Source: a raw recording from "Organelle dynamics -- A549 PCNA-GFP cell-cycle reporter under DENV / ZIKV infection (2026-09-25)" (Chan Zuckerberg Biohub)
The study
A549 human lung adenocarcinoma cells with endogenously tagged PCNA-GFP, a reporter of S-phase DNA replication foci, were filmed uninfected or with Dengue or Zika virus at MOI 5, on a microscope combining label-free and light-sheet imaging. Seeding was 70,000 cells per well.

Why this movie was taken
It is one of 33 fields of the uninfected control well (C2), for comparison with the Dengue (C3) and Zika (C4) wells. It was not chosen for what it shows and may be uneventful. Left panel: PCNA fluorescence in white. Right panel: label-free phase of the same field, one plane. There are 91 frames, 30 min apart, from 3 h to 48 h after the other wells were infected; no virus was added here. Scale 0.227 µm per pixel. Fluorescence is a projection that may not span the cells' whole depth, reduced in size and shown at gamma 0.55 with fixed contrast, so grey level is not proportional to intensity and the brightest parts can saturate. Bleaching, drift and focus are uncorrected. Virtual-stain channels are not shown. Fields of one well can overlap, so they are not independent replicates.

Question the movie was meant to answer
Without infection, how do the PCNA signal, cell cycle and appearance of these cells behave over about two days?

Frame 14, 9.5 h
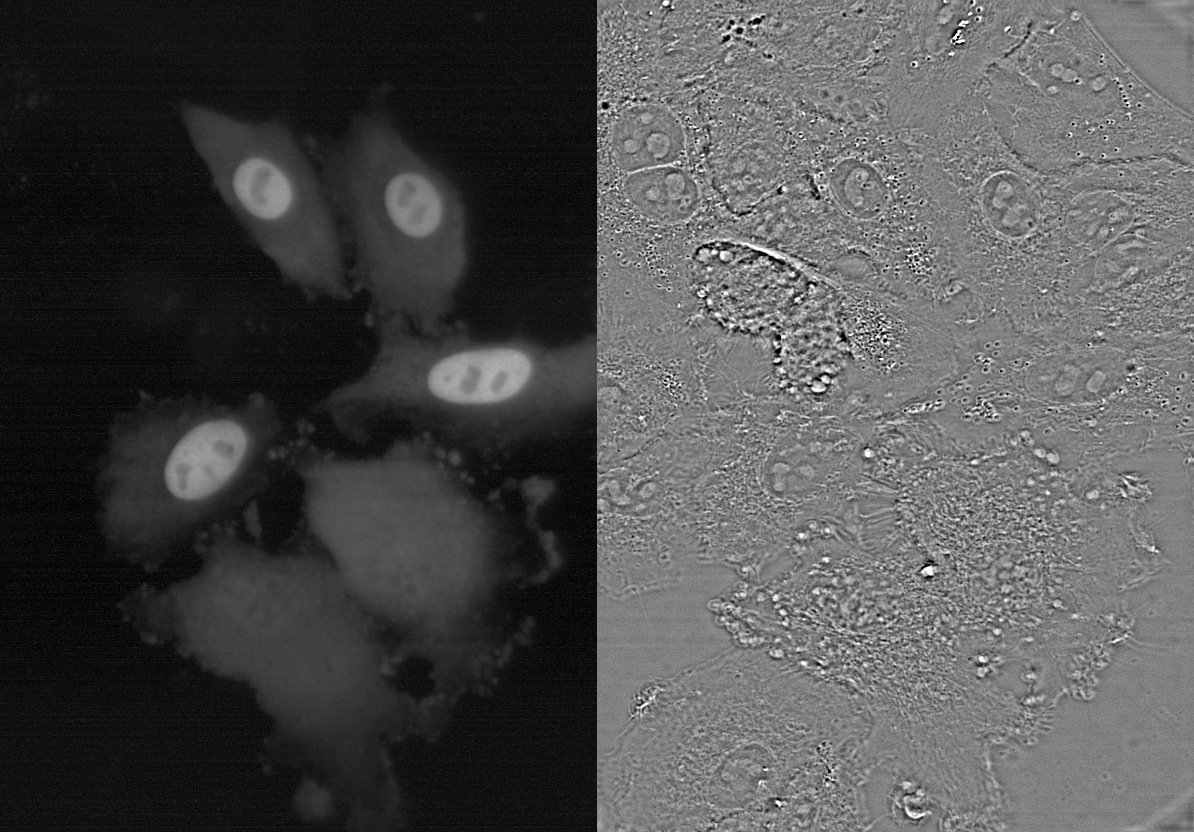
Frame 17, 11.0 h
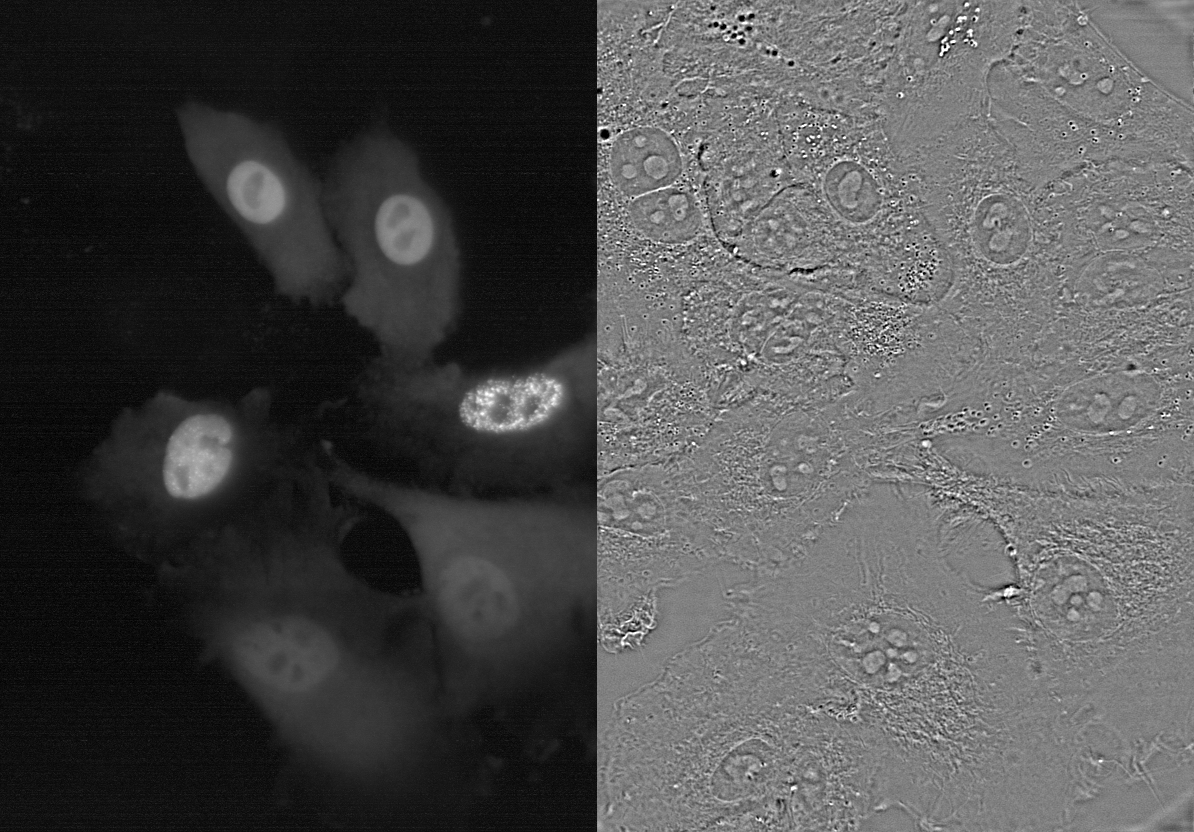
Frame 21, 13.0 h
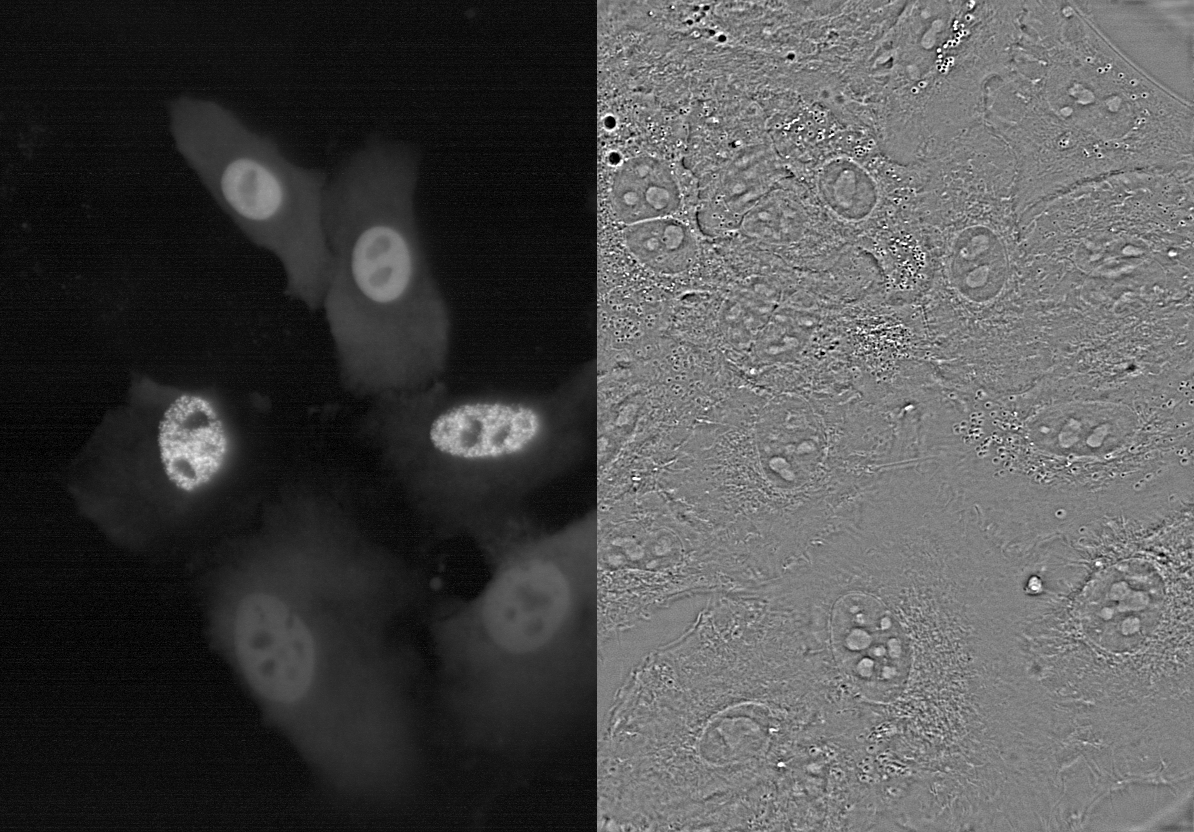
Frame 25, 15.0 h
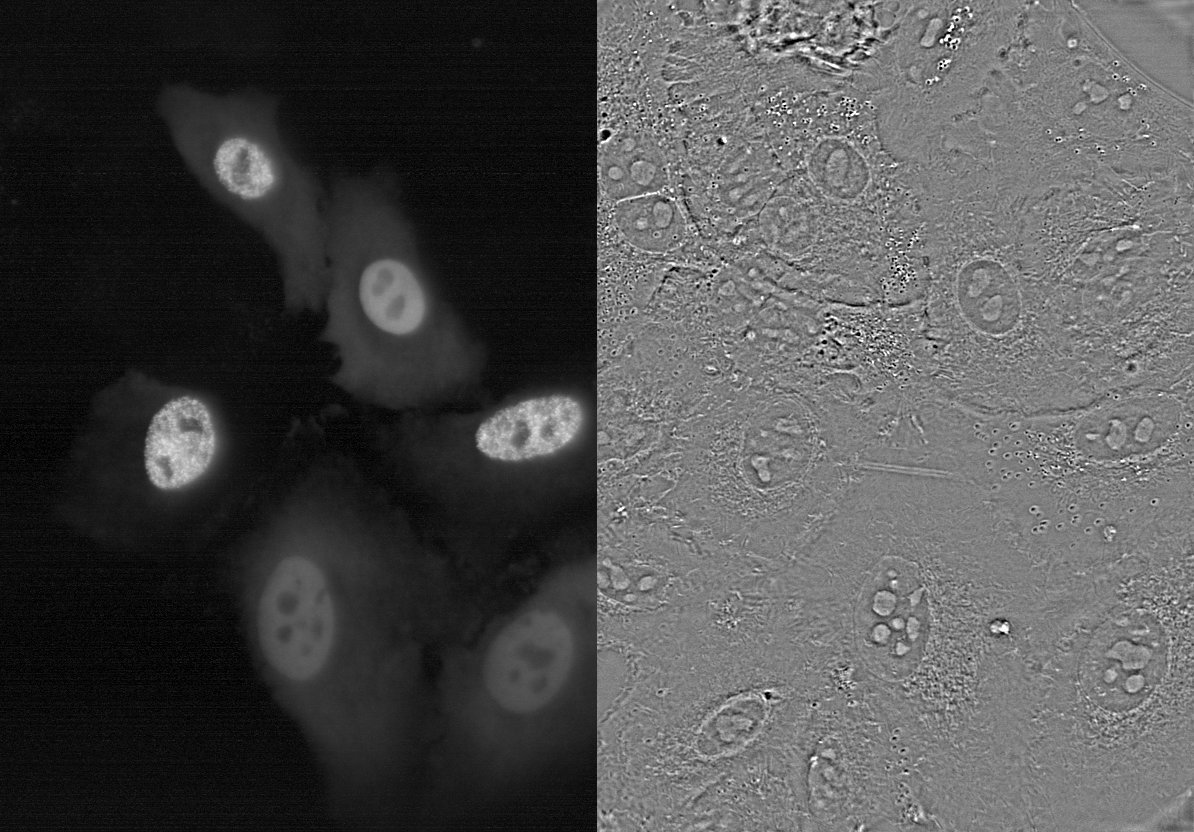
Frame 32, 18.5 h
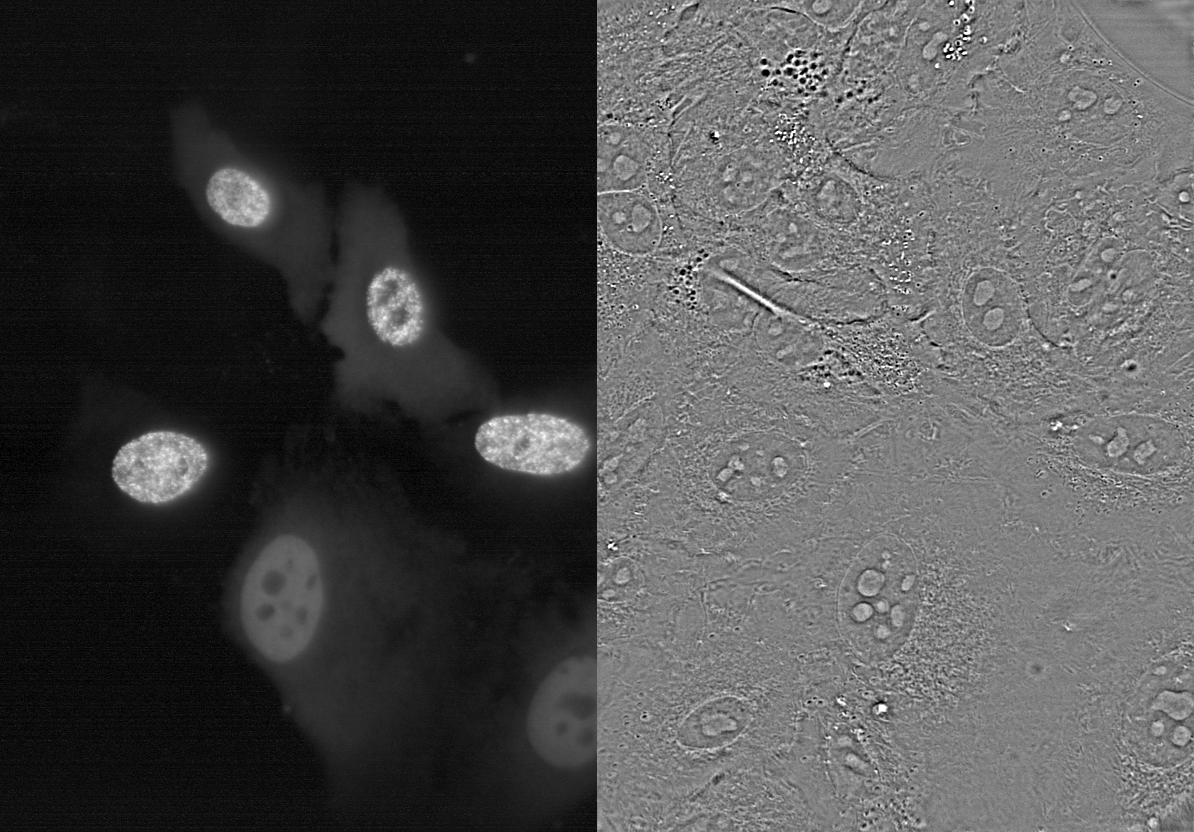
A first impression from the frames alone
The cytoplasmic PCNA pool falls near S entry and does not return in G2 after the clamps unload. Seen: the central cell's cytoplasm is clearly visible at 9.5 h and much dimmer at 10.5 h, when foci appear. The second small-nucleus cell has a grey cytoplasm and moderate nucleus in G1 (17.0 h), but a very bright, diffuse nucleus with near-dark cytoplasm in G2 (32.5-33.5 h). The left cell looks the same in G2 (27.0-28.5 h), as did the very large cell at 3.0-6.5 h before its mitosis. Cytoplasm also dims around the second small-nucleus cell's daughters as each enters S. Inference: chromatin loading could act as a sink at S onset, but G2 PCNA is diffuse and still nuclear, so loading alone cannot explain it. Import, export, or total PCNA may change state at S entry and stay changed until mitosis. If so, the nuclear-to-cytoplasmic ratio would tell G1 from G2 in a single frame. The upper-left lineage partly breaks the rule, keeping bright cytoplasm during S. Thinning by spreading and the display gamma are confounds.

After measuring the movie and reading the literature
Cytoplasmic PCNA fades gradually, no S-entry drop
In most tracked cells the replication protein PCNA faded gradually from the cytoplasm before and during DNA replication, with no special drop at its start, and in 8 of 12 cells followed long enough it was still below its earlier level once replication ended, though it often crept up again before division.

The proposed fall of cytoplasmic PCNA near S entry is not there as an event, and its failure to return in G2 holds for many cells but not all.

I linearised the display, tracked nuclei in five uninfected fields and aligned cells to S onset and exit. The nucleus brightens sharply at the first foci, so the alignment works. The cytoplasm merely continues a decline under way in G1: it is steeper after onset in 12 of 27 cells, with no kink in any window or after glare correction. By 6-8 h into S it is below late G1 in 21 of 25 cells. The first reader's striking examples mislead: the central and left cells dim before their foci appear, together, as a giant neighbour divides beside them. The second small-nucleus cell shows no change at onset and fades over the next eleven hours.

After foci vanish, early-G2 cytoplasm is below late G1 in 8 of 12 paired cells. The left and second small-nucleus cells stay flat and low until division. But from late S to the end of the tracks the signal rose in 14 of 18 cells (median 1.21, some end frames already mitotic), and two cells ended clearly above late G1. The other movies repeat this unevenly: clear in two, mixed in one, untestable in one.

The nuclear-to-cytoplasmic ratio rose from late G1 to G2 in 12 of 12 cells and separates G1 from G2 with AUC 0.97, but nuclear area alone gives 0.93, and a cell never seen in S tripled its ratio too.

The best explanation, inferred and not tested, is a mitotic reset. Nuclear breakdown spills PCNA; import, growth and spreading then lower the cytoplasmic level, and a trimer of tagged PCNA should leak out slowly. No transport switch is needed. Thinning alone remains a serious rival (about 28%).

Could the projection have produced it? Partly. It does not conserve signal across nuclear breakdown and may miss depth, so flattening could lower cytoplasmic values with no loss of protein. Pooling does not create the two named time courses, but can blur a small step in a few cells. Glare raises rather than lowers S/G2 cytoplasm; saturation compresses late-S nuclear values. All uninfected fields are one well.

The nearest paper opened, PMC5464964, already shows the nuclear cycle of endogenous PCNA and its dispersal at mitosis. What is left is a 2D cytoplasmic time course that known biology predicts, hence modest interest. Decisive tests would be 3D concentrations with cell thickness, and photobleaching in G1 and G2.

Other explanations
1. Thinning by spreading and growth as the main cause: about 28%. For: central and left cells dim together at f12-16, before foci, as a giant neighbour divides and spreads beside them; the left nucleus dims too (339 to 274). V1, with no S phase, lost cytoplasm 41 to 21 while its nucleus rose 93 to 160, so its N/C rose about threefold as well; a rising N/C therefore does not exclude thinning. Of five long non-S tracks four fell and one rose (26 to 48); three of the fallers are in the Zika field, so only one uninfected non-S cell fell and one rose, and those three ended with less nuclear signal too. Against: V1 ended at N/C about 7.6, below the G2 median of 18.5.
2. Transport switch at S entry: about 5%. Predicted kink absent (12 of 27). A small or opposed change cannot be excluded in 2D.
3. Chromatin loading as the main sink: about 3%. The fall begins before foci and mostly persists after they go.
4. Glare, bleaching, display, black point: about 4%. Glare (left-cell G2 ring 20 at 10 px, 4 at 26 px) raises S/G2 cytoplasm, so it opposes the fall; correction does not change the conclusions. Background flat at 1.4-4.5. Saturation in late S reached 20% of nuclear pixels in a frame, 42% in one cell; it affects nuclear values. Bleaching was not separately measured.

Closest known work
Nearest, PMC5464964 (Zerjatke 2017; opened, passages only): endogenous mRuby-PCNA aligned to S onset; nuclear PCNA lower in G1 and rising around S, granularity lost at S/G2, redistribution to cytoplasm at nuclear breakdown. Same nuclear cycle and mitotic dispersal. In the passages read, cytoplasmic levels were quantified for cyclins, not PCNA. Left as new here: only the continuous 2D cytoplasmic time course without an S-entry kink, and the G1/G2 N/C comparison.
PMC4448323 (opened, passages only): PCNA evenly distributed over the nucleus in G1 and G2; no cytoplasmic discriminator found.
PMC5977546 (opened, passages only): worm GFP::PCN-1 nuclear in S, cytoplasmic after nuclear breakdown; embryo cycles have negligible gap phases.
PMC5069676 (opened, passages only): export-dependent cytosolic PCNA in leukaemia cells; not cell-cycle timing.
PMC4725372 (opened, no match for the words sought): two mobility populations of PCNA.
PMC3501000 (not opened; abstract opening only): neutrophil cytosolic PCNA with an export sequence.

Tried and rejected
Local-threshold segmentation took in cytoplasm and missed nuclei; replaced by half-height masks. Manual-seed tracks of the upper-left daughters failed; automatic tracks were used. Watershed cytoplasmic totals leaked into neighbours in several frames; only frames with plausible footprints were read. Mass balance across nuclear breakdown failed. S-entry kink sought with 1 h steps, 2-6 h windows and glare correction: none. N/C as evidence against thinning was withdrawn because V1 shows the same direction. No systematic infected-uninfected comparison (one Zika field). The call budget is used up, so no further tests could be run.

